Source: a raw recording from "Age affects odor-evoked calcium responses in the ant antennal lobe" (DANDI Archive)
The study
Two-photon calcium imaging of the antennal lobe in living clonal raider ants (Ooceraea biroi), to ask whether odour coding differs between young, nurse-like workers (about two weeks old) and older, forager-like workers (about two months old). Ants received five general odorants and two alarm pheromones, at 3% or 48% in paraffin oil, or the solvent.

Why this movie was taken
It is one recording of many in that collection, not chosen for what it shows. A 20-day-old worker (young group) gets 48% propionic acid, a general odorant, triggered from 2.4 to 7.4 s. GCaMP6s, in Orco-positive olfactory sensory axons in the glomeruli, is brighter when calcium rises. Right antennal lobe; up is lateral, right anterior, though the picture may be rotated or mirrored. Top row: mean of 4 planes 25-70 µm deep; bottom: 4 planes 85-130 µm deep, with separate contrast. Left: fluorescence. Right: dF/F against the first 3 volumes (dark grey no change, brighter a rise, black a fall). 40 volumes, 1.21 s apart, 0 to 47.18 s; 0.385 µm per pixel. Only 8 of 33 planes are used, so some glomeruli are missed. Aligned in x and y only: depth shifts can cause flicker or mottling, and bleaching slow dimming.

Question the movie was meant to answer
Does calcium in the glomeruli change when this young ant is given propionic acid, and if so where, when and for how long?

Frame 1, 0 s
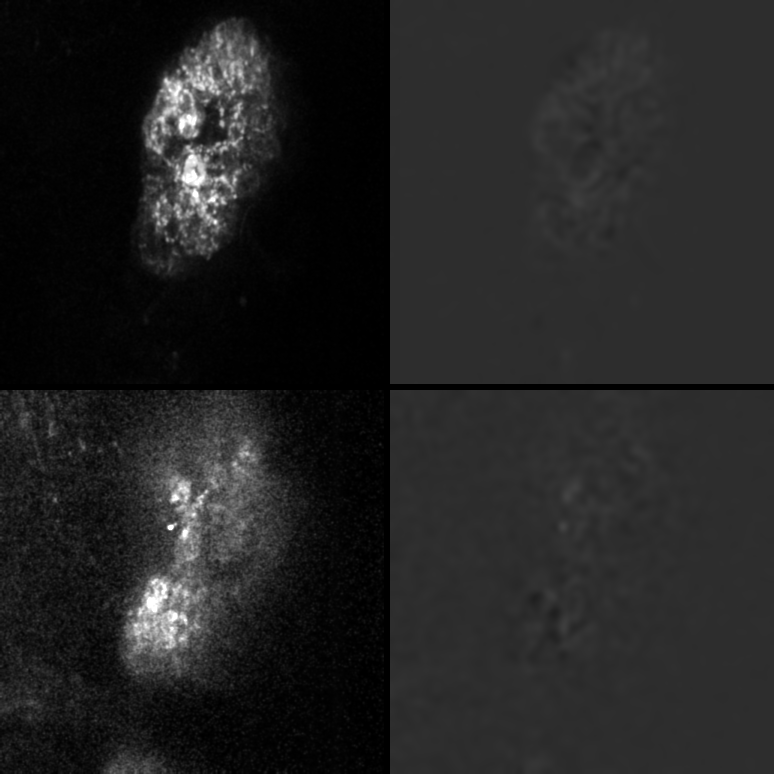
The antennal lobe is the ant's first olfactory relay. Sensory neurons in the antenna send axons here, and those sharing a receptor generally converge on one glomerulus, where they synapse with projection neurons and local interneurons. Clonal raider ants have roughly 500 glomeruli, so an odour can be encoded by which of them become active. Odorant binding opens receptor-Orco channels, spikes travel down the axons, and calcium enters the terminals. GCaMP6s reports that presynaptic calcium, not the activity of the downstream neurons, and its slow decay will prolong brief events. The test is whether propionic acid recruits particular glomeruli. In other insects, short-chain acids are detected largely by ionotropic receptors, whose neurons often lack Orco, so the labelled axons may carry only part of the response.

The lobe is now at rest, before odour. Superficially, axon terminals pack a continuous field of small glomeruli around a dark, unlabelled gap, with two compact glomeruli beside it brightest; that could reflect dense innervation, strong expression or higher resting calcium. Deeper, labelled terminals form a large medial cluster and a sparser lateral strand. The dF/F is nearly flat at both depths, as expected for a volume within its own baseline; its faint mottling gives no evidence of glomerular activity.

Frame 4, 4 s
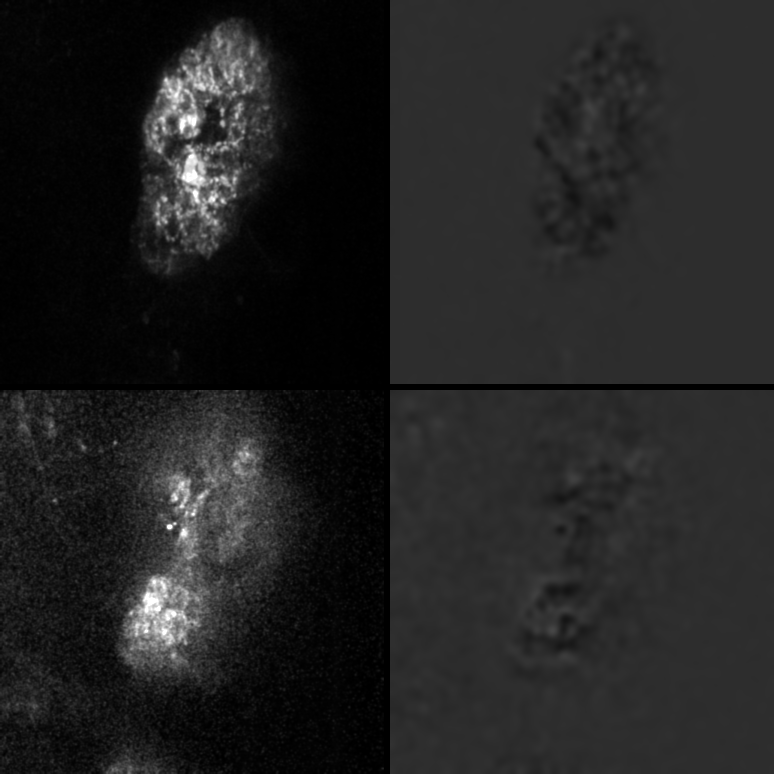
No glomerulus has visibly switched on about 1.2 s after the odour trigger. The superficial sensory terminals have dimmed by about 6% since the first volume, but nearly all of that fall came before the trigger, so propionic acid cannot have caused it. Other recordings from this collection, with other ants and another general odorant or an alarm pheromone, begin with a similar small fade, which fits GCaMP6s bleaching or settling under the laser. The remaining mottling, including small rises in the deep medial cluster, is finer than whole glomeruli. The superficial terminals keep their arrangement and the lobe does not move sideways, so any change in the sampled depth is probably small.

Real inhibition is possible: odours can suppress spontaneous firing in sensory neurons, and GABA-releasing local neurons can reduce calcium entry into axon terminals. Either should probably dim whole glomeruli, which is not evident here. Because the trigger may precede odour arrival at the antenna, it is too early to call this a non-response.

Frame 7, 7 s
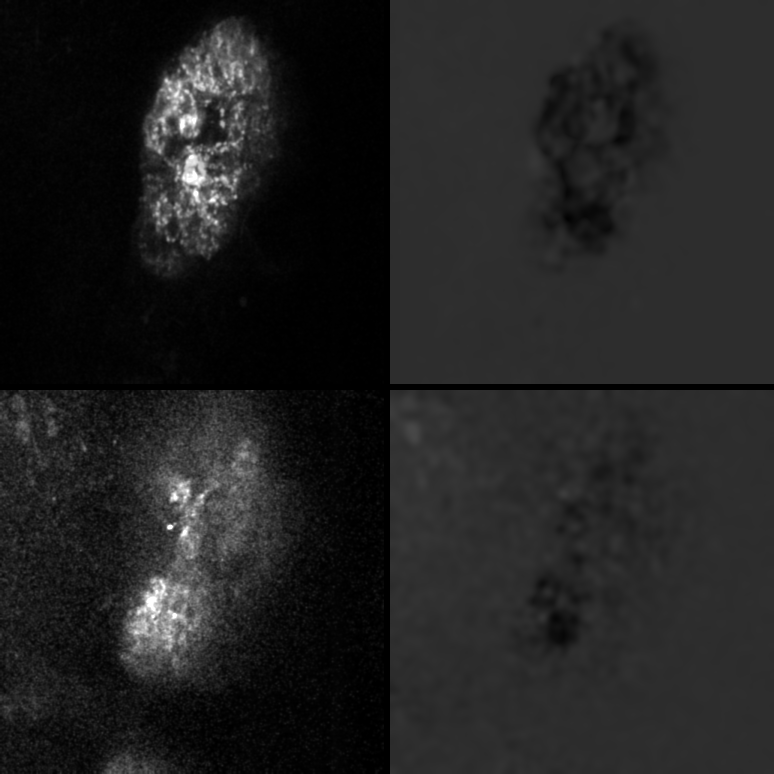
The first candidate for an odour-evoked calcium rise appears as the stimulus ends: a small patch of sensory terminals at the posterior edge of the superficial lobe brightens by about 9% at 6 s and 23% at 7 s, while the lobe around it fades. It is still faint, but the edge of the lobe does not move, so terminals are probably brightening in place. Most other terminals keep losing GCaMP6s signal. The loss is uneven: the medial superficial lobe is down about 17%, against about 8% in less affected terminals, and a patch of the deep medial cluster darkens where small rises had been.

The even part of this fade continues one that began before the odour, so bleaching probably contributes. The extra medial loss is not explained by uniform bleaching, and a real drop in presynaptic calcium is plausible, through reduced spontaneous firing or GABAergic inhibition of the terminals. Movement still competes, since faint structures beyond the lobe's posterolateral side also brighten by about 20%; but the superficial terminals keep their fine arrangement.

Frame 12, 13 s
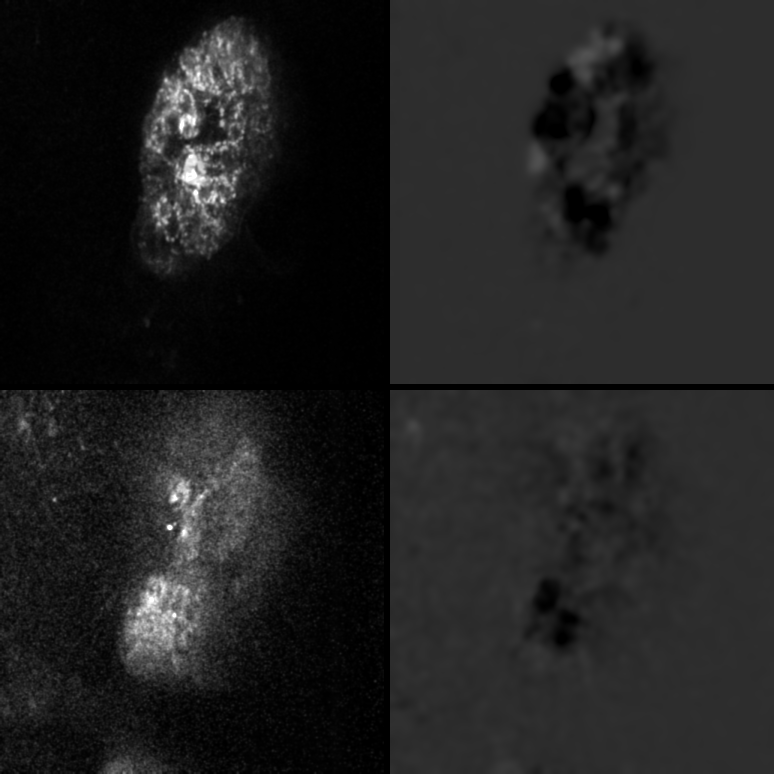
The antennal lobe now shows its clearest odour-timed response. A patch of sensory terminals about 10 µm across, roughly the size of a glomerulus, brightens strongly at the posterior superficial edge: 35% above baseline at 8 s, 70% by 10 s and about 85% from 11 to 13 s, while its surroundings fade. The lobe's edge stays put, so propionic acid has probably raised presynaptic calcium in at least one Orco-positive input. Terminals at the lateral end also rise, by about 15% at 13 s. A rise that peaks after the trigger ends could reflect odour delay, lingering odour and GCaMP6s's slow decay.

At the same time, losses condense into compact patches in the posterolateral and medial superficial lobe, about 27% below baseline, and in the deep medial cluster. Their terminals become fainter without changing arrangement, which favours lower calcium over a new section. In a second propionic acid trial in this ant, the map of rises and losses at this time is similar, although the posterior-edge rise is weak; in its alarm pheromone trial the posterolateral terminals brighten instead. In flies, propionic acid also gives negative responses in some glomeruli [PMC5960692]. Suppression could arise at the antenna or through GABA at the terminals; a reproducible movement remains possible.

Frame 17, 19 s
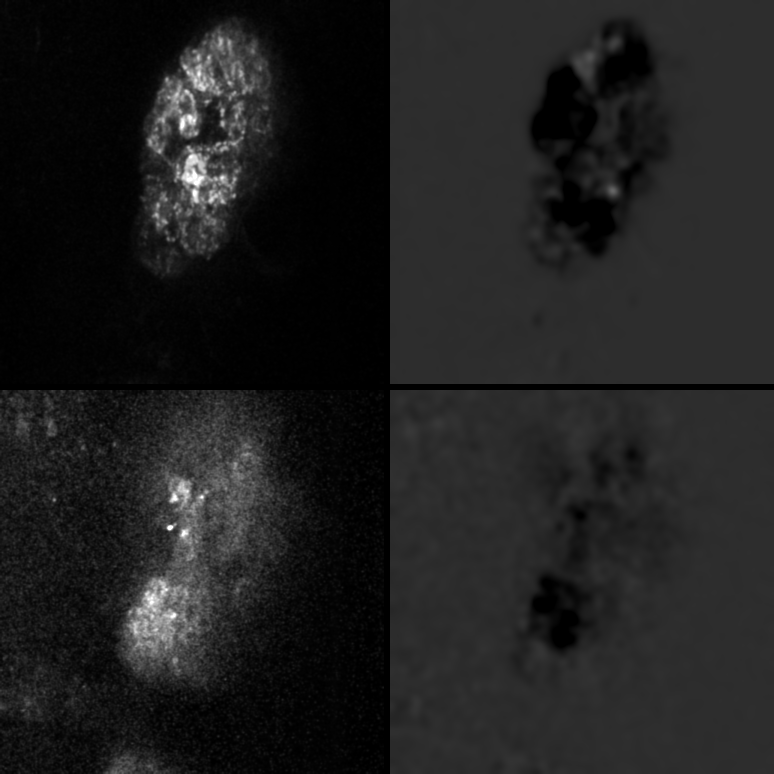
The brief excitation at the posterior edge ends while the presynaptic losses deepen. The edge terminals are still about 65% above baseline at 15 s, 20-40% above it at 17-18 s, and back at baseline by 19 s, a rise and fall that fits lingering odour and the slow decay of GCaMP6s. Terminals at the lateral end stay 7-17% above baseline even as the lobe around them dims, so their rise is sustained. A small new rise appears beside the medial patch from about 17 s.

The posterolateral patches merge and drop to about 60% of baseline, the medial patch widens, and terminals at the anterolateral end darken clearly from about 17 s. The deep medial patches persist and, by 19 s, have spread. A loss still growing almost 12 s after a 5 s odour pulse is late for direct inhibition, although lingering odour or prolonged GABAergic inhibition could sustain it. The dimmed terminals still largely keep their arrangement, and labelled tissue beyond the medial side of the lobe stays steady, so displacement in depth is not clearly seen; bleaching adds to the general fade. The loss widens at 17 s, recedes at 18 s and returns at 19 s, so slight movement also contributes.

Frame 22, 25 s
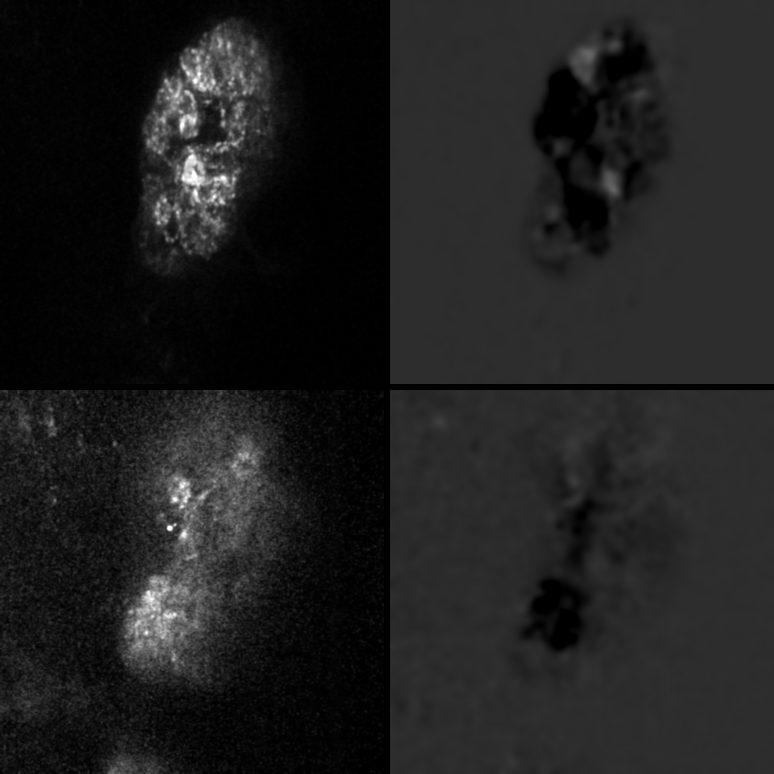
The losses stop deepening while two weak excitations persist or grow. The posterolateral terminals level off at about 62-65% of baseline and the medial ones at about two thirds. Terminals at the lateral end hold 10-17% above baseline. Those beside the medial patch climb to nearly 30% above it at 23-25 s. That rise began about 9 s after the trigger ended, late for a direct response, but a late rise also develops at this site in a second propionic acid trial in the same ant and not in its alarm pheromone trial. A delayed response or release from inhibition is therefore plausible. In flies, some negative responses to acids are followed by rises after the odour [PMC5960692], though not necessarily at neighbouring sites.

The two depths differ. The superficial terminals keep most of their fine arrangement, which supports changing calcium there. In the deep planes, a thin axon-like process and a compact cluster of terminals toward the lateral end stand out from about 22 s, and the medial cluster changes texture as its dark patches merge. Slow movement in depth, with bleaching, is thus a stronger explanation for the deep loss than for the superficial pattern.

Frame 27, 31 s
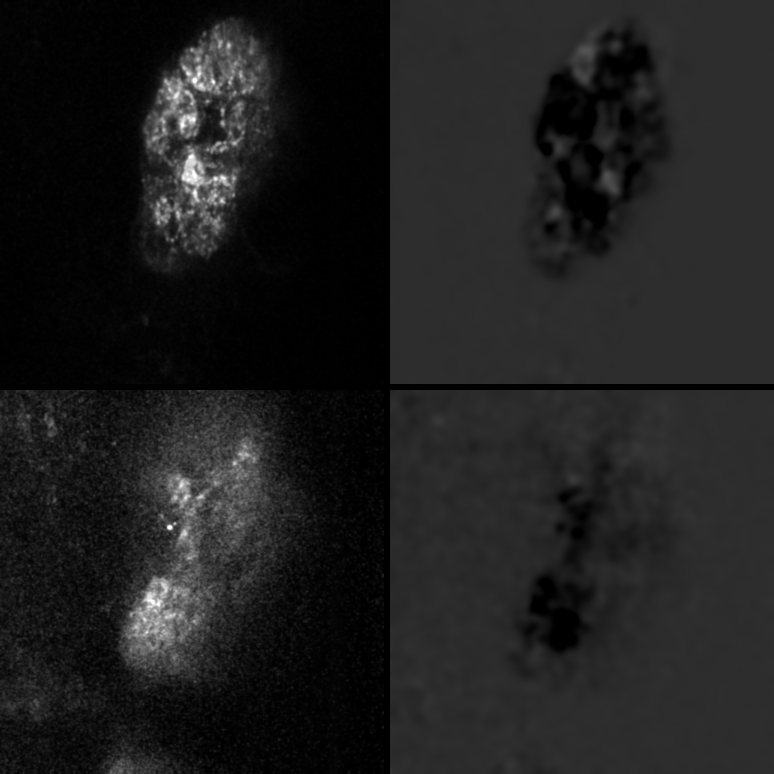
The compact superficial pattern begins to fade more than 20 s after the trigger ended, with no new odour-locked activity. The posterolateral terminals regain some signal, from about 65% of baseline at 25 s to about 72% at 30 s, and the medial ones recover slightly. The late rise beside the medial patch holds until about 28 s and then weakens, and the lateral-end rise also declines. Meanwhile small losses spread through the anterior and lateral superficial lobe and reach the surroundings of the brightest glomerulus. Compact patches easing while the rest of the lobe dims slightly is what a slowly recovering inhibition on top of a general fade could look like, though movement could also even out the contrast.

The deep planes give less support for calcium. Terminals at the lateral edge of the medial cluster resolve into a small ring, and the axon-like process can be followed further toward the lateral cluster, so the section has probably shifted slightly there. The merged deep loss breaks up only partly. Tissue beyond the medial side of the lobe has not brightened, so any shift is small.

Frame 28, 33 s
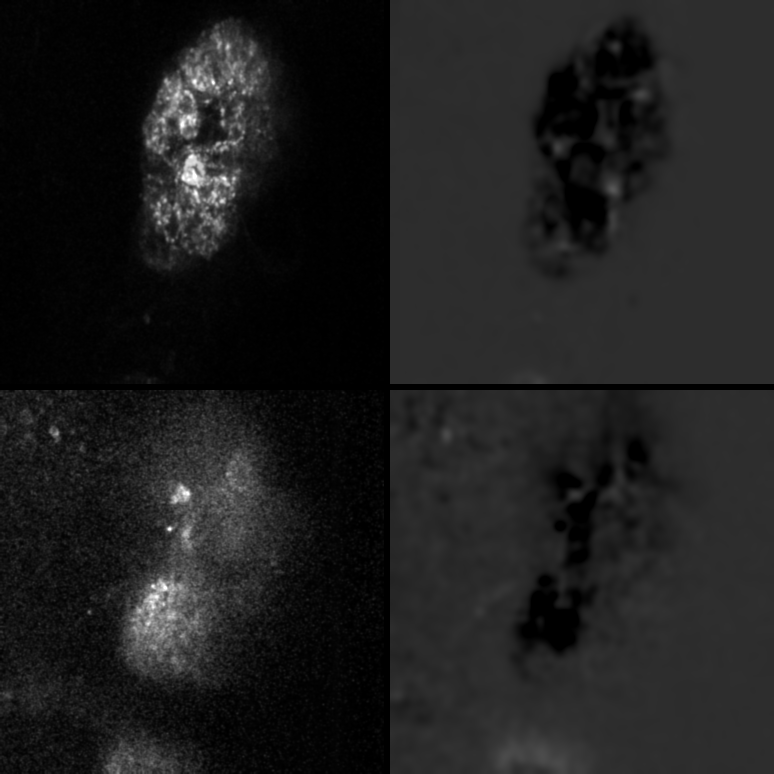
The brain most likely begins to jump in depth here, about 25 s after the odour trigger ended, and the sensory terminals give no sign of a new response. In little more than a second, the deep axon-like process and the terminals it reached at the lateral end almost vanish, while the small ring at the edge of the medial cluster breaks into bright points. Falling calcium would dim axons but should not redraw their anatomy so abruptly, and GCaMP6s usually decays more gradually. Labelled tissue beyond the medial side of the lobe brightens at the same moment, by about 60% in the deep planes and faintly in the superficial ones, after holding steady until now, so the shift probably involves the brain as a whole.

The superficial terminals still keep most of their arrangement, so at this moment the movement mainly affects the deep planes. The lateral-end rise nevertheless disappears between two volumes. Because it goes with the jump, its loss says little about when that calcium would have fallen. The movement is sudden, perhaps from the ant's muscles or gut, unlike the slower changes before it.

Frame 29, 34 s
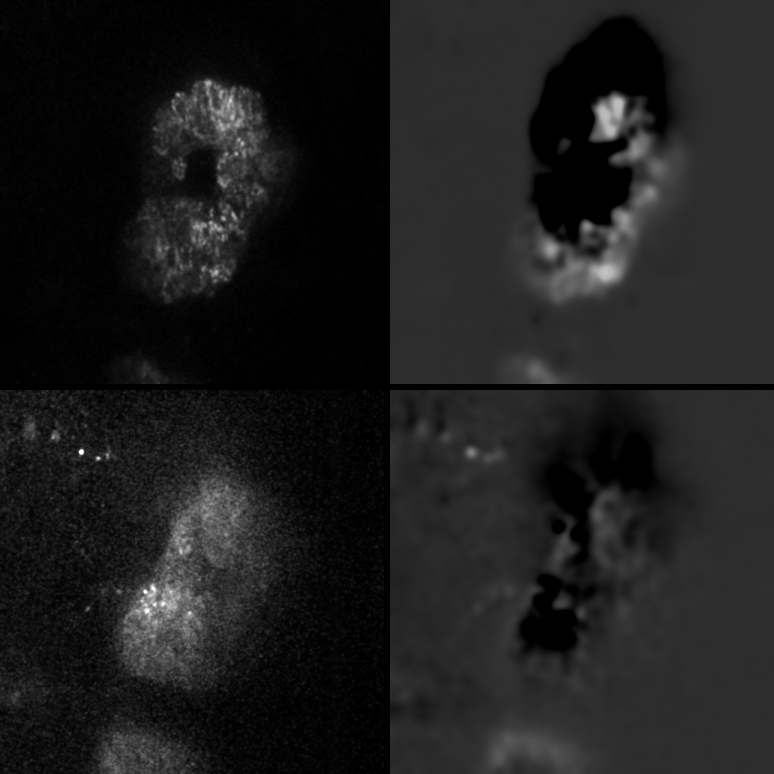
The brain makes its largest movement so far, about 27 s after the odour trigger ended, so this sudden change is not a response of the sensory axons. Within one volume, the superficial lobe is replaced by a different section lying about 14 µm further medially: the lateral end drops out, the unlabelled gap sits further medially and the brightest glomerulus is gone. The strongest apparent rise lies where terminals now occupy the old gap, a central loss where the new gap replaces the bright glomerulus, and the rises along the anterior and medial edges where the outline has shifted. Calcium cannot relocate anatomy like this.

Labelled tissue beyond the medial side, previously clear mainly in the deep planes, now shows superficially, so these planes probably sample deeper brain. The deep lateral and medial clusters also appear joined by a continuous strand. The jump at 33 s now looks like the start of this movement, probably a muscle or gut contraction. In this volume, dF/F against the original baseline cannot be read as glomerular calcium.

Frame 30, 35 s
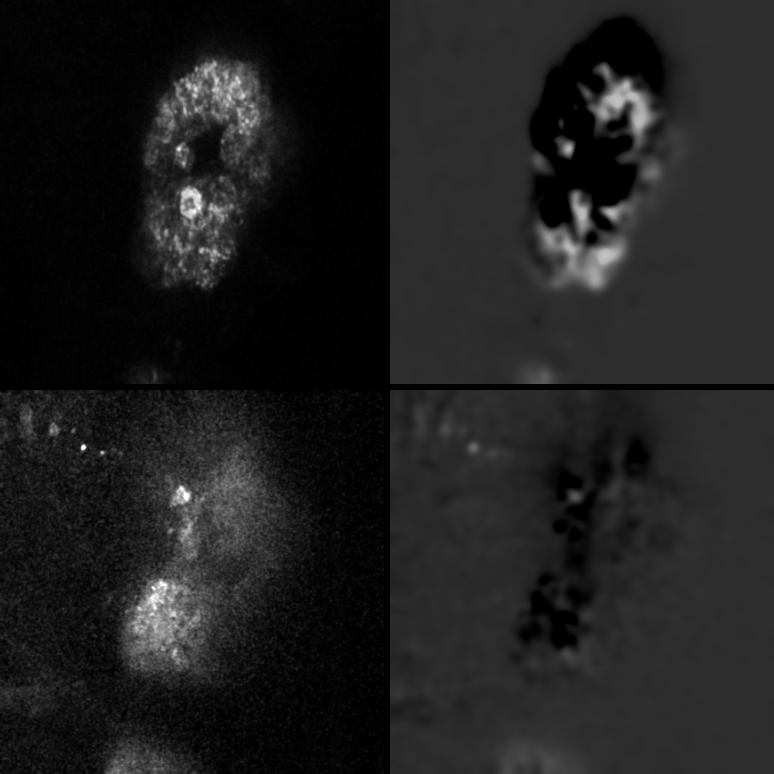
The brain is probably moving part of the way back after its large displacement. About 28 s after the odour trigger ended, the superficial planes again hold a compact, bright glomerulus with a darker core just medial to the unlabelled gap, and a smaller bright one beside the gap. These are probably the two glomeruli that stood out at rest. Their return within one volume shows that they had left the sampled planes rather than fallen silent, which supports movement over a collapse of presynaptic calcium.

The return is incomplete: the lobe's outline has moved back laterally, but its original lateral end is still missing, and the brightest glomerulus lies medial to its baseline place, so paired rises and losses remain. In the deep planes, the continuous strand breaks up, leaving a bright lateral cluster of terminals, and the losses shrink. Labelled tissue beyond the medial side also recedes. A brief muscle or gut contraction, now relaxing, could do this, but the source is not visible. No odour response can be read here.

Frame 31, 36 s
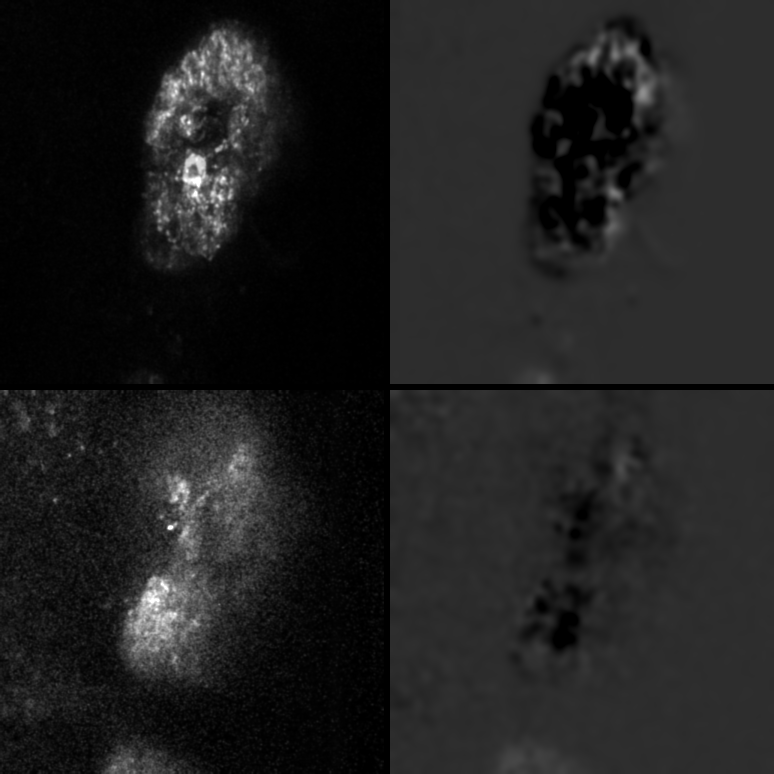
The brain continues to relax back toward its resting position, about 29 s after the odour trigger ended. In one volume the superficial lobe slides laterally: its missing lateral end returns, and the brightest glomerulus, still with its dark core, moves laterally too. The strong apparent rises at the medial end vanish as the outline retreats, confirming that they were displaced terminals, not excited ones. In the deep planes, terminals at the anterolateral end reappear and losses in the medial cluster shrink slightly.

The return is still incomplete in depth. Faint ring-like terminals now lie within the formerly dark gap, and labelled tissue beyond the medial side remains brighter than at baseline. The broad superficial loss therefore probably reflects a residual mismatch of planes, perhaps with some bleaching, rather than silenced sensory axons. A transient lasting a few seconds fits a muscle or gut contraction, though its source remains unseen. The movie offers no readable propionic acid signal here.

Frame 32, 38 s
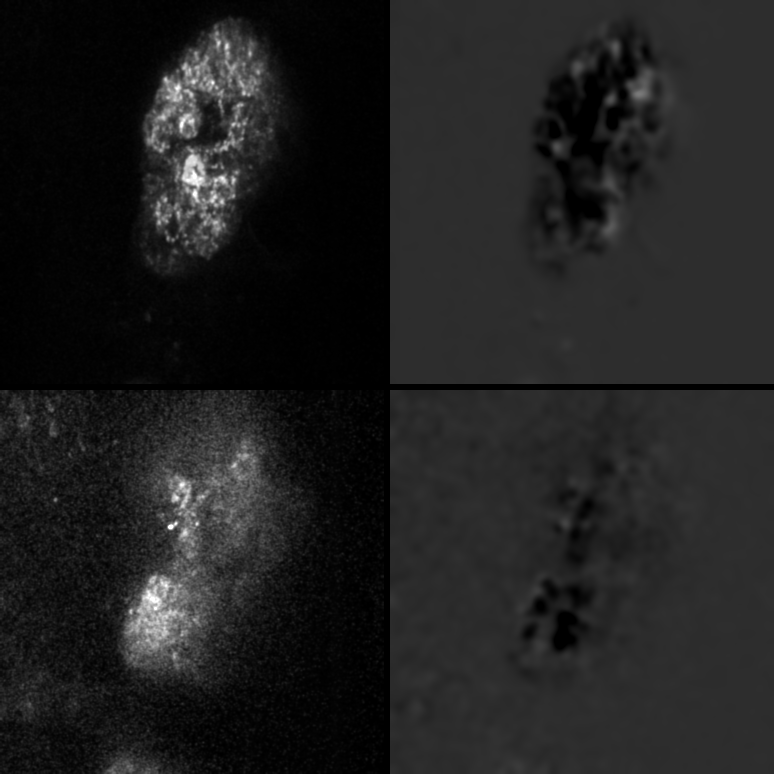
The brain has nearly settled back, about 30 s after the odour trigger ended, and the sensory terminals regain GCaMP6s signal largely because familiar parts of the lobe re-enter the planes. Superficially, the smaller bright glomerulus beside the gap resolves again as a ring, most of the faint terminals that had intruded into the gap are gone, and the broad loss breaks into smaller patches. The extra brightness of labelled tissue beyond the medial side nearly disappears at both depths, and the deep anterolateral rise fades with it. This joint reversal at sites inside and outside the lobe supports a brief whole-brain movement rather than sudden calcium recovery.

With the planes almost restored, the compact posterolateral and medial losses have mostly eased: these terminals are at about 78% of baseline, close to the 85% of the whole lobe. Part of this recovery was already under way before the jump, so suppression that had largely worn off fits, although a slightly different section could also contribute. The deep medial cluster is partly recovered but still low. Small rises along the anterior edge sit beside losses, so they are weak evidence for excitation.

